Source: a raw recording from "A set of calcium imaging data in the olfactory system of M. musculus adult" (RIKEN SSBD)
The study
In vivo two-photon GCaMP imaging at several stages of the adult mouse olfactory system (sensory neuron cell bodies, their axon terminals in bulb glomeruli, mitral/tufted cells), comparing activity during nasal airflow and during odors. This is one of many recordings, not picked for what it shows; it may be uneventful.

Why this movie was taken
It is trial 1 at airflow rate 200 (probably mL/min) in field anterior1; other trials use rates such as 50, 100 and 300. GCaMP (variant not recorded) reports calcium in olfactory sensory neuron axon terminals in glomeruli. Both panels show the same 509 x 509 µm field, 1.99 µm per pixel. Left: fluorescence in gray, fixed contrast, lightly smoothed. Right: dF/F against the mean of 0-9 s, blurred by 4 µm: black no change, red +12%, yellow +32%, white +60% or more, blue -10%, cyan -20%. 104 frames, 0.429 s apart, 0.0-44.2 s, 3-frame running mean. Stimulus times are not recorded; onset near 13 s is inferred from sampled trials of the series, and the end is unknown. No motion or bleaching correction; detector offset not subtracted. The scan is too slow to resolve sniffs, and fast flicker or banding may be aliasing.

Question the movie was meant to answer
Does calcium signal in sensory axon terminals change during nasal airflow at this rate, and if so when and in which parts of the field?

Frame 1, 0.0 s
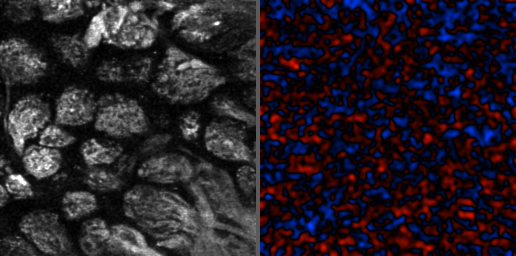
Sensory axons from the nose end here in glomeruli, the rounded islands of GCaMP-filled neuropil. In mice, each glomerulus typically collects axons from sensory neurons sharing one odorant receptor, so neighbours can respond independently. The striated bundles sweeping into glomeruli at one corner of the field are probably olfactory nerve fascicles. The dark gaps probably hold periglomerular cell bodies, glia and vessels, which lack the sensor.

When a sensory neuron fires, spikes open presynaptic calcium channels; calcium drives glutamate release onto mitral, tufted and periglomerular cells, and GCaMP reports that entry. Inhibitory feedback onto the terminals, through GABA-B and dopamine D2 receptors, can reduce it. The experiment asks whether airflow alone recruits these axons. Other work found that many sensory neurons respond to mechanical pressure through the same cAMP cascade that odors use, though trace odorants in the air could also excite them.

The terminals are now at baseline, before the inferred airflow onset. Small rises and falls in dF/F are scattered across glomeruli and gaps alike, without following any glomerular outline, as expected from photon noise rather than coordinated firing. Glomeruli differ in resting brightness, but that combines axon density, sensor expression, depth and resting calcium, so it does not rank their activity.

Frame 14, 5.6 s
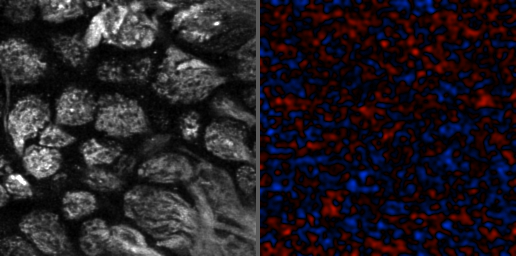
The sensory terminals stay at rest, with no glomerulus showing a clear, sustained calcium rise before the inferred airflow onset. Resting fluorescence in the glomeruli and nerve bundles is essentially unchanged. Weak, broad bands of dF/F come and go, crossing glomeruli and sensor-poor gaps alike, so they do not follow axon territories. They run mainly along the scan lines while the tissue keeps its in-plane position to within about 0.2 µm, so light-level fluctuation, or slight focus change with breathing or pulse, is more likely than sideways brain movement.

One possible exception is a small round glomerulus below the centre-left group, which rises by about 3% on average between 4.7 and 5.2 s, with a few spots reaching 8-10%, and is already fading at 5.6 s. Sparse spontaneous firing in axons sharing one receptor could do this, since olfactory receptors are known to have basal activity that drives cAMP signalling without odor. However, the rise is only two to three times this glomerulus's own baseline flicker, and frame averaging makes neighbouring times partly share data, so I would not yet call it a response.

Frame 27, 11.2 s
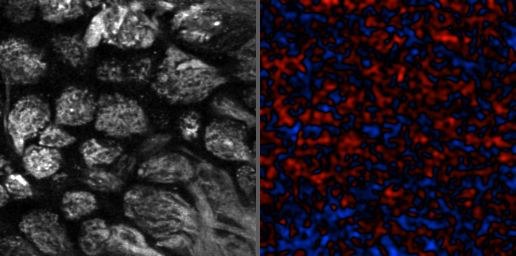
The sensory terminals still appear to be at rest before the inferred airflow onset, with no glomerulus filling with a sustained calcium rise. The candidate in the small round glomerulus faded by 6.4 s and did not return, so noise is now the simpler reading, although one brief burst of basal firing cannot be excluded.

By 10.3 and 11.2 s, weak positive dF/F is more widespread through the upper and middle field, while part of the lower field dips. These changes are only about 1% on average and cross glomeruli and sensor-poor gaps alike, as light-level drift or a slight focus change would, rather than axon groups being recruited separately.

A faint rise of about 3% appears in the small bright glomerulus at the edge beside the left group at 8.6-9.4 s and is lost by 9.9 s. It could be spontaneous receptor-driven firing, but it is only about twice that glomerulus's own flicker, and tiny shifts at a bright border can mimic it.

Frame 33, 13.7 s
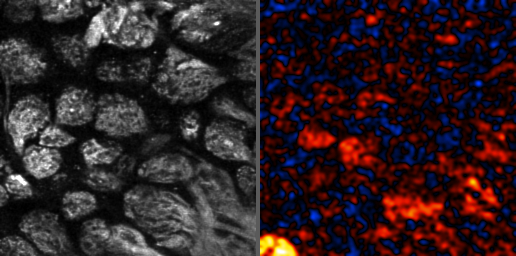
Sensory axons in a subset of glomeruli are now taking up calcium, the first clear response, close to the inferred airflow onset. The dim glomerulus in the lower-left corner rises by about 13% at 13.3 s and averages about 33% at 13.7 s, with its hottest points near 60%. The large striated glomerulus beside the nerve bundles begins more weakly, about 4% at 13.3 s and 10% at 13.7 s. By 13.7 s, the small wedge-shaped glomerulus in the left group, part of its neighbour and patches along the nerve bundles join at about 8-13%.

Unlike the earlier bands, these rises largely follow axon territories, while adjacent and upper glomeruli stay near baseline and the tissue does not shift, so movement or light drift is a poor explanation. Airflow is probably driving receptor-defined axon groups to different degrees, but pressure and trace odorants remain indistinguishable. Frame averaging blurs onset, so weaker groups may only appear later.

The small round glomerulus that flickered upward earlier dips by about 4% from 12.0 to 12.9 s and returns to baseline by 13.7 s, so its axons may have a modest, fluctuating basal activity.

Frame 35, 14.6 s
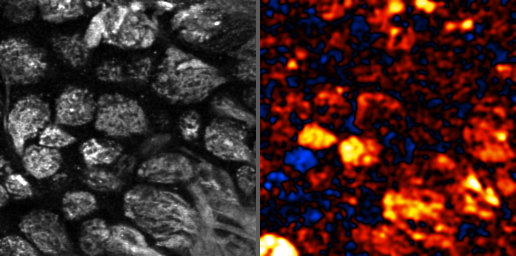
Receptor-defined axon groups are taking up more calcium while further groups join, so the drive has continued for over a second. The lower-left corner glomerulus now averages about 50%, with about half of it at 60% or more; the wedge reaches about 30%, the brighter side of its neighbour nearly 40%, and the large striated glomerulus roughly 20%. The round lateral glomerulus rises more weakly, about 12%, with one hot spot. The patches along the nerve bundles average about a third, more at their hottest points, with quiet strips between, so probably only some axon bundles or their terminal branches are active.

Along the upper edge of the field, compact patches join from 14.2 s and climb to about 30-35%. The tissue stays in place to within about 0.2 µm, and the same patches rise in repeat trials of this field, so these are probably airflow-driven axons, either fascicles or parts of glomeruli, rather than displaced tissue. A central glomerulus brightens mainly along its upper rim, by about 7%.

The round glomerulus touching the wedge instead falls by about 5%, beginning at 14.2 s. Its axons may be losing basal firing, or interneurons recruited by active neighbours may be suppressing terminal calcium entry.

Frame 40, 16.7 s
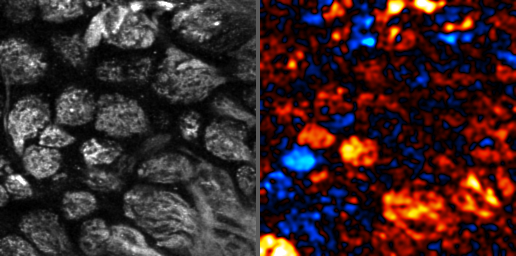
Receptor-defined axon groups now diverge over time: some hold raised calcium while others adapt or fall below rest. The wedge peaks near 14.6-15.0 s, then declines to about 16%. Its neighbour is strongest at 15.0-15.4 s and falls proportionally less, from about 32% to 21%, while the striated glomerulus holds near 17% and the nerve-bundle patches near 27%. The corner glomerulus remains strong at about 40%, and the round lateral glomerulus fades to about 4%. Differing transduction adaptation, or feedback onto the terminals, could explain this.

The strongest upper-edge patches instead keep climbing to about 50%, making them among the most active axons in the field.

The round glomerulus touching the wedge falls steadily to about -15% across its outline, and a small bright glomerulus at the nearby edge dips about 6%. A whole-glomerulus fall without a matching rise on one border makes a focus shift less likely and implies appreciable resting calcium. It deepens as the wedge wanes, so suppression by the wedge alone fits poorly; reduced basal firing or broader interneuron inhibition is probable.

Between the upper-edge patches, compact dips reach -15 to -18% and the left lobe of the lobed glomerulus falls about 6%. They recur at the same places in repeat trials, so they are tied to the airflow: suppressed axons are likely, though dilating vessels or an airflow-locked change in depth could contribute.

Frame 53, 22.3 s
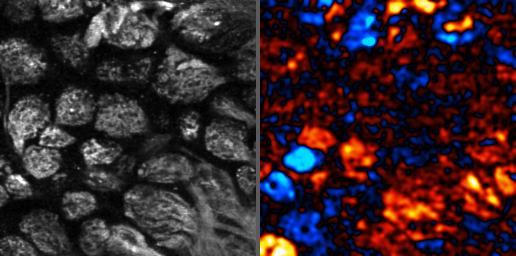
Receptor-defined axon groups have settled into a slower phase, with adaptation in some, sustained drive in others and suppression in a third set. The wedge levels off near 15% and its neighbour falls to about 14%, nearer 20% on its brighter side, while the striated glomerulus wanes more gently to about 13%. The corner glomerulus still averages about 36%, and the upper-edge patches hold about 35-40%. A small glomerulus at the lateral edge beside the nerve bundles instead strengthens from about 10% to nearly 20%, so its axons are probably recruited slowly or adapt little.

The round glomerulus touching the wedge reaches -20% or below over its centre and stays there from about 20 s. The small bright glomerulus at the nearby edge deepens to about -11%, and the larger one above the corner, which had briefly brightened, dips about 7%. Bleaching should not spare their neighbours, so lost basal firing or sustained presynaptic inhibition fits better.

The compact dips along the upper edge and the left lobe of the lobed glomerulus also hold, at about -20% and -11%. Their steadiness follows the sustained airflow, as the upper-edge rises do, so they are probably part of the response rather than drifting tissue.

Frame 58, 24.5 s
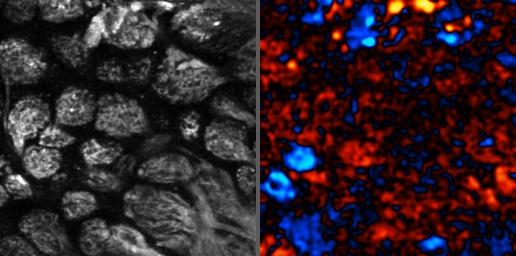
Receptor-defined axon groups that held raised calcium through the plateau now lose it together, so the drive to them has probably stopped. They change little until 23.2 s, weaken at 23.6 s, then fall quickly: by 24.5 s the corner glomerulus drops from about 35% to 7%, the striated glomerulus to about 4%, and the wedge to about 5%. Glomeruli with different adaptation rates falling in step points to airflow ending near 23.5 s, about 10 s after the first rise, as calcium is cleared and GCaMP unbinds it; repeat trials turn off at the same time.

The nerve-bundle hot spots fall too, from about 23% to 10%, as expected of axonal activity. The upper-edge patches lag, still at 32-37% from about 40-45%, and the small lateral-edge glomerulus still holds about 12%, so their axons may keep firing longer or clear calcium more slowly.

The suppressed glomeruli do not rebound: the round one shrinks only slightly from its deepest level, while the small bright one and the one above the corner stay down. A compact patch at the striated glomerulus's base drops to about -14%. Slow presynaptic inhibition or delayed return of basal firing could explain this lag; in slices, interneuron dopamine release can last tens of seconds (PMC7304284). The upper-edge dips also persist, at -18 to -19%, resembling the other slow suppressions.

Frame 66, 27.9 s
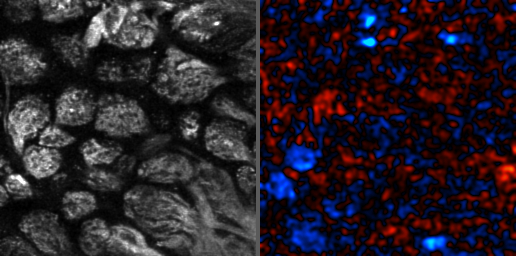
The airflow-driven calcium in the sensory terminals has now been almost entirely cleared, while the suppressed axon groups are beginning a slower recovery. The corner glomerulus returns close to rest by 25.7 s, the striated glomerulus sits near baseline, and the wedge's neighbour fades over the next two seconds. The upper-edge patches decay one to two seconds later, from about 30% at 24.9 s to 5-8% at 27.0 s, so they were slowly decaying axonal activity.

The round suppressed glomerulus climbs from about -13% on average at 24.9 s to roughly -7% now, and the small bright one at the edge recovers in parallel; the larger one above the corner changes less. GCaMP binds calcium quickly, so the sensor should not limit this recovery. Receptor-driven basal firing is probably resuming gradually, or presynaptic inhibition is wearing off. Neither recovering group overshoots its baseline.

The small lateral-edge glomerulus decays more slowly than the other active groups and still holds about 7%, perhaps through prolonged transduction or lingering odorant. The compact patch at the striated glomerulus's base stays near -15%, and the upper-edge dips remain at -15 to -18%, long after the rises beside them have gone. Such lone dips fit lasting suppression, or a slow vascular change, better than a shift of a bright border.

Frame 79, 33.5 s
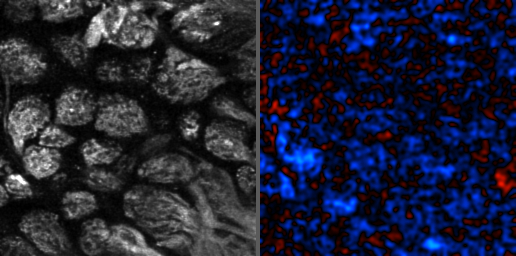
Most receptor-defined axon groups stay near rest about 10 s after the drive probably ended, and no new wave of calcium entry appears. The round suppressed glomerulus has not completed its recovery: it sits about 8% low, softens to -5% at 31.7 s and dips again to about -9% by 33.5 s. The small bright edge glomerulus comes within about 4% of its neighbours, and the larger one above the corner merges with its surroundings. Basal firing may still be reduced in the round group, but from 29.6 s most glomeruli drift weakly negative together, so a light-level or focus change probably contributes. Bleaching alone is a poor explanation, because another trial at this rate drifts the other way.

The small round glomerulus below the centre-left group stays about 5-7% low from 29.6 s. Having fluctuated before airflow, its axons probably have variable basal activity, and repeat trials do not show this dip, so it need not be an airflow aftereffect.

The small lateral-edge glomerulus keeps about 5-8%, some 7% above its neighbours. This far outlasts calcium clearance elsewhere and recurs in repeat trials, suggesting continued firing rather than a chance shift. The compact upper-edge dips ease from about -17% to -10%, as slowly recovering suppression would.

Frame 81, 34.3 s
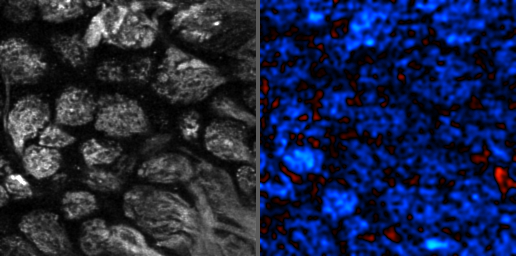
Sensory terminals across most of the field drop slightly together, by a few percent within 0.9 s, with no new airflow-like recruitment. The dip now traces many glomeruli, including the large central and triangular ones, while the few weak positives lie mostly in sensor-poor gaps. A shared fall in basal firing is possible, but bright and dim structures lose nearly the same fraction of their light, so a small focus or light-level change is simpler: unsubtracted detector offset would mute the same loss in dark gaps. The step is too quick for bleaching.

Two axon groups remain clearly below this common dip. The round suppressed glomerulus stays near -11% and the small round one falls to about -10% across most of its outline, each about 5-6% below its neighbours, so both probably have reduced basal calcium.

The small lateral-edge glomerulus falls with the rest to about 4% on average, but still stands some 8% above its neighbours, so its own calcium has probably not fallen further. The rise is now concentrated along its inner side, so some axons may remain active longer, although a local shift could also sharpen one border.

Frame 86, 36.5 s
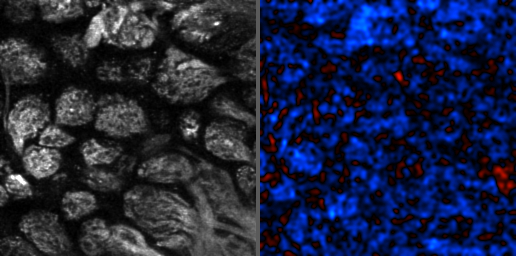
The two most reduced axon groups are drifting back toward the rest of the field, with no new airflow-like recruitment. The round suppressed glomerulus eases from about -11% to -7% and no longer stands out as a uniformly low disc; the small round one breaks into patches. About 12 s after the drive probably ended, the round one lies about 4% below its neighbours, so its basal calcium is recovering slightly. The common dip also softens by 36.0-36.5 s, and the small round group's gap to its neighbours narrows by only about 1%, so most of its apparent recovery is focus or light level returning.

The left lobe of the large lobed glomerulus at the upper edge stays near -9%, about 6% below its neighbours. This lobe fell during the airflow and has stayed low since, so prolonged suppression of one set of its axons fits better than a new displacement.

The small lateral-edge glomerulus keeps about 4%, some 7% above its neighbours, and its rise now covers more of its outline, which favours prolonged firing over a border shift.

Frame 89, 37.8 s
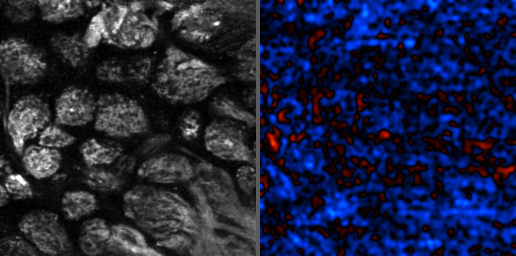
The sensory terminals show no renewed airflow-like recruitment; the new pattern is mainly in horizontal bands. From 37.3 s, weak rises spread across the middle of the field while dips gather above and below, crossing several glomeruli, gaps and nerve bundles. Small rises appear along the lower border of the large central glomerulus and beside the tapered end of the large left one. Axons sharing a receptor should not respond as strips along the scan lines. The tissue's in-plane position is steady, so light level or depth changing during each scan, perhaps with breathing or pulse, is more likely than firing or sideways movement.

The round suppressed glomerulus keeps blending into its surroundings, with only a patchy dip near -5%, about 2% below its neighbours, consistent with its basal calcium having largely recovered. The small round one stays about 8% low in patches, some 5% below its neighbours, so it has not recovered.

The small lateral-edge glomerulus loses most of its remaining rise, which contracts to a strip along its upper border by 37.8 s and averages near zero, about 3% above its neighbours. Waning axonal activity would do this, although the bands crossing it blur the timing.

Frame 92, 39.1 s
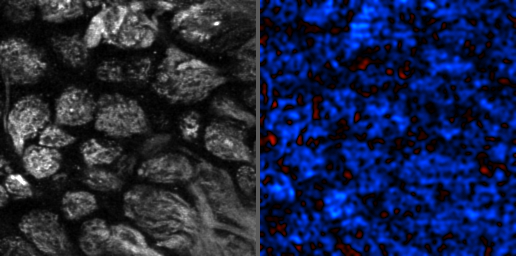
The sensory terminals remain without airflow-like recruitment, and the banded mid-field rises dissolve by 38.6 s into a weak, field-wide dip. The rises at the lower border of the large central glomerulus and beside the tapered end of the large left one shrink too. Such brief changes, shared across receptor territories, fit light level or depth returning better than axons falling silent.

The small lateral-edge glomerulus sinks to about -4% with the field-wide dip, leaving it only about 1% above its neighbours and a spot in the adjoining sensor-poor gap. Its long calcium elevation has therefore nearly ended, some 15 s after the drive probably stopped. Losing the last strip as the bands vanish means that part may not have been firing.

The small round glomerulus again shows a compact dip near -9%, but the whole field has fallen too, and it stays about 4% below its neighbours. The small bright edge glomerulus likewise dips to about -8%, mostly with the common change. The round suppressed one is only patchily low, within about 1% of the other glomeruli at 39.0 s, so its basal calcium is close to recovered, within the uncertainty of the drift.

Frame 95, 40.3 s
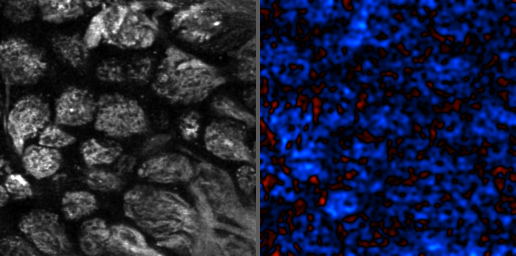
The sensory terminals stay near rest, with no new airflow-like recruitment. The weak field-wide dip softens by 40.3 s, in glomeruli, gaps and nerve bundles together, so light level or focus recovering is more likely than axon groups resuming firing at once.

The small round glomerulus is the clearest exception: it holds a compact dip near -8 to -9% throughout, about 4-5% below its neighbours, supporting slightly reduced basal calcium in its axons. The round suppressed glomerulus stays near -7% in patches and again lies about 4% below its neighbours, so it is still only partly recovered. The small bright edge glomerulus comes back to about -3% by 40.3 s, level with its neighbours, so its earlier airflow suppression has ended.

The small lateral-edge glomerulus returns to about zero on average, some 3% above its neighbours, with weak rises along parts of its outline. That is close to the flicker, so a faint residue of activity and a slight border effect are about equally plausible.

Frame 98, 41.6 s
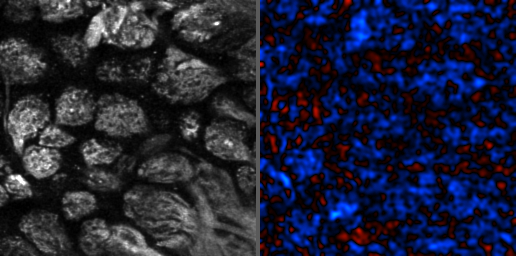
The sensory terminals remain near rest, with no new airflow-like recruitment about 18 s after the drive probably ended. The weak common dip breaks up further into small rises and falls crossing glomeruli and gaps alike, so noise and small light-level changes now dominate most of the field.

The round suppressed glomerulus is still about 5-6% low across most of its outline, and is clearest as a disc at 41.2 s while its surroundings return toward zero. It remains some 3% below its neighbours, so its axons have probably not fully regained basal calcium.

The small round glomerulus looks changed, its compact dip contracting to a stronger crescent along its lower border as weak rises appear around the tops of the glomeruli just below. Averaged over its terminals it is still about 4% below its neighbours, as before, and the tissue has not shifted, so its basal calcium has probably not changed; a weak band crossing this row is enough to redraw the outline. The small bright edge glomerulus dips only as a border strip.

The small lateral-edge glomerulus's rise shrinks to spots.

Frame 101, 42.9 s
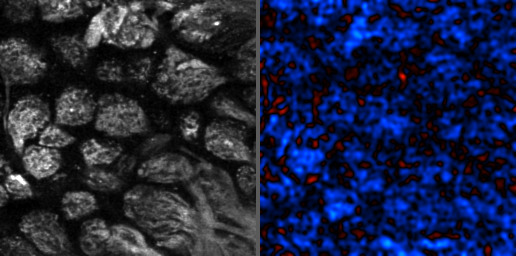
The sensory terminals show no new airflow-like recruitment, and a weak dip spreads again through much of the field by 42.9 s. Because it involves many glomeruli as well as some gaps, focus or light level remains more likely than a shared loss of firing.

The round suppressed glomerulus still stands out, deepening slightly to about -8% across most of its outline at 42.9 s, about 5% below its neighbours. A small rise appears at its lower border, but a rim effect alone would not lower the whole disc. Its axons have probably not regained their basal calcium about 19 s after the drive ended, although the common dip accounts for a large part of the apparent deficit.

In the small round glomerulus, the crescent broadens back over most of the outline by 42.5 s while the rises just below it fade. Its average stays about 4% below its neighbours, so a small, steady reduction in basal calcium remains plausible there.

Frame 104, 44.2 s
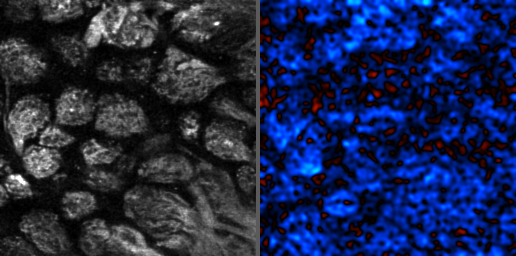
The sensory terminals end the recording without renewed airflow-like recruitment. The weak common dip sorts into broad horizontal bands by 44.2 s: the upper glomeruli fall, a strip below them rises slightly, and the striated glomerulus and nerve bundles fall by roughly 5-6%. Those axons were active during the airflow, but glomeruli that barely responded fall just as far, so this is not a late undershoot; bands crossing receptor territories and gaps fit a light-level or depth change better.

The round suppressed glomerulus stays about 10% low, most evenly at 43.3 s and then more toward its lower side. Allowing for the common dip, it lies about 5% below its neighbours some 20 s after the drive probably ended, and a similar late deficit follows airflow in repeat trials, so basal calcium in its axons has probably recovered only partly. The small round glomerulus keeps its low outline, about 4% below its neighbours, but is split by a near-baseline streak; repeat trials lack a comparable deficit, leaving its cause uncertain.

Overall, this trial supports selective, reversible recruitment of some axon groups from about 13 to 24 s, with suppression of a few others; it cannot separate pressure from trace odorants.

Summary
Olfactory sensory axons, typically sorted by receptor, fill each glomerulus; when they fire, calcium enters their terminals and drives transmitter release. Until about 13 s the terminals stayed near rest, with only weak flicker. From 13.3 s calcium rose in a subset: the lower-left corner glomerulus (about 50% on average, over 60% in parts), patches along the upper edge (reaching about 50%), the wedge (about 30%) and its neighbour (about 40% on its brighter side), patches along the nerve bundles (about a third) and the striated glomerulus (about 20%). The wedge waned from about 15 s while others held, so axon groups probably differ in adaptation or in feedback onto their terminals. The round glomerulus touching the wedge fell instead, reaching about -20% at its centre, through lost basal firing or presynaptic inhibition; smaller falls occurred in the small bright edge glomerulus, the one above the corner and parts of the upper edge. From 23.6 s the raised groups fell together, and most neared rest by 25-28 s, suggesting that the drive stopped and calcium was cleared. The round glomerulus recovered only partly. Afterward no new recruitment appeared; weak common dips and bands probably reflect light-level or focus changes, since the tissue hardly moved sideways.

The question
Yes, as far as inferred timing allows. Terminal calcium changes in step with the inferred airflow: it rises at 13.3-13.7 s, is widespread at 14.6 s, persists to about 23.2 s and collapses by 24.5 s. The rises are selective: the corner, wedge, wedge's neighbour and striated glomeruli, the nerve-bundle patches and the upper-edge patches are clearest, while central and triangular glomeruli change by only a few percent. The round glomerulus decreases, most strongly at about 20-24 s. Baseline frames lack such patterns. Two further trials at this rate and one at 300 repeat the pattern, rises and falls alike, with the same onset and offset; most excitatory groups respond more strongly at 300, and in one trial at 50 they respond only briefly. These other trials are few. Stimulus times are unrecorded, so the link to airflow still rests on inference, and the recording cannot separate pressure from trace odorants or reveal sniff-locked activity. In other work, about half of glomeruli receive axons that respond to airflow (PMC13116878).

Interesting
1. Calcium falls in the round glomerulus while the adjoining wedge rises (14.6 s onward). This could mean reduced receptor-driven basal firing or interneuron inhibition of the terminals. I am confident of the fall, which recurs in every trial compared. At rate 50 it persists after the neighbours' rises have gone, which argues against inhibition that needs their continued activity, though slow inhibition remains possible. Repeat trials with GABA-B and D2 blockers, plus recordings from the same neurons' cell bodies, would test this.

2. Active groups decay differently during the drive but fall together afterward. Receptor-specific adaptation or local feedback could explain this; I am fairly confident of the different time courses. Varying airflow duration, with and without those blockers, could separate the two. Filtered air and cAMP-pathway knockouts would help with what drives the response.

3. The small lateral-edge glomerulus strengthens slowly to nearly 20%, then stays about 7% above its neighbours until about 36 s. Because a similar lingering rise follows airflow in repeat trials, prolonged transduction, lingering odorant or continued firing is more likely than chance displacement, but my confidence is only moderate. Motion-corrected imaging with a calcium-insensitive reference fluorophore would decide.

4. Compact rises and dips side by side along the upper edge look like moving tissue, yet the field shifts by less than about 0.2 µm there and the same pattern returns in repeat trials. Axon fascicles or parts of glomeruli responding with opposite signs is the likeliest reading; an airflow-locked change in depth, or vessel dilation at the dips, remains possible. A volumetric scan with the reference fluorophore would separate them.

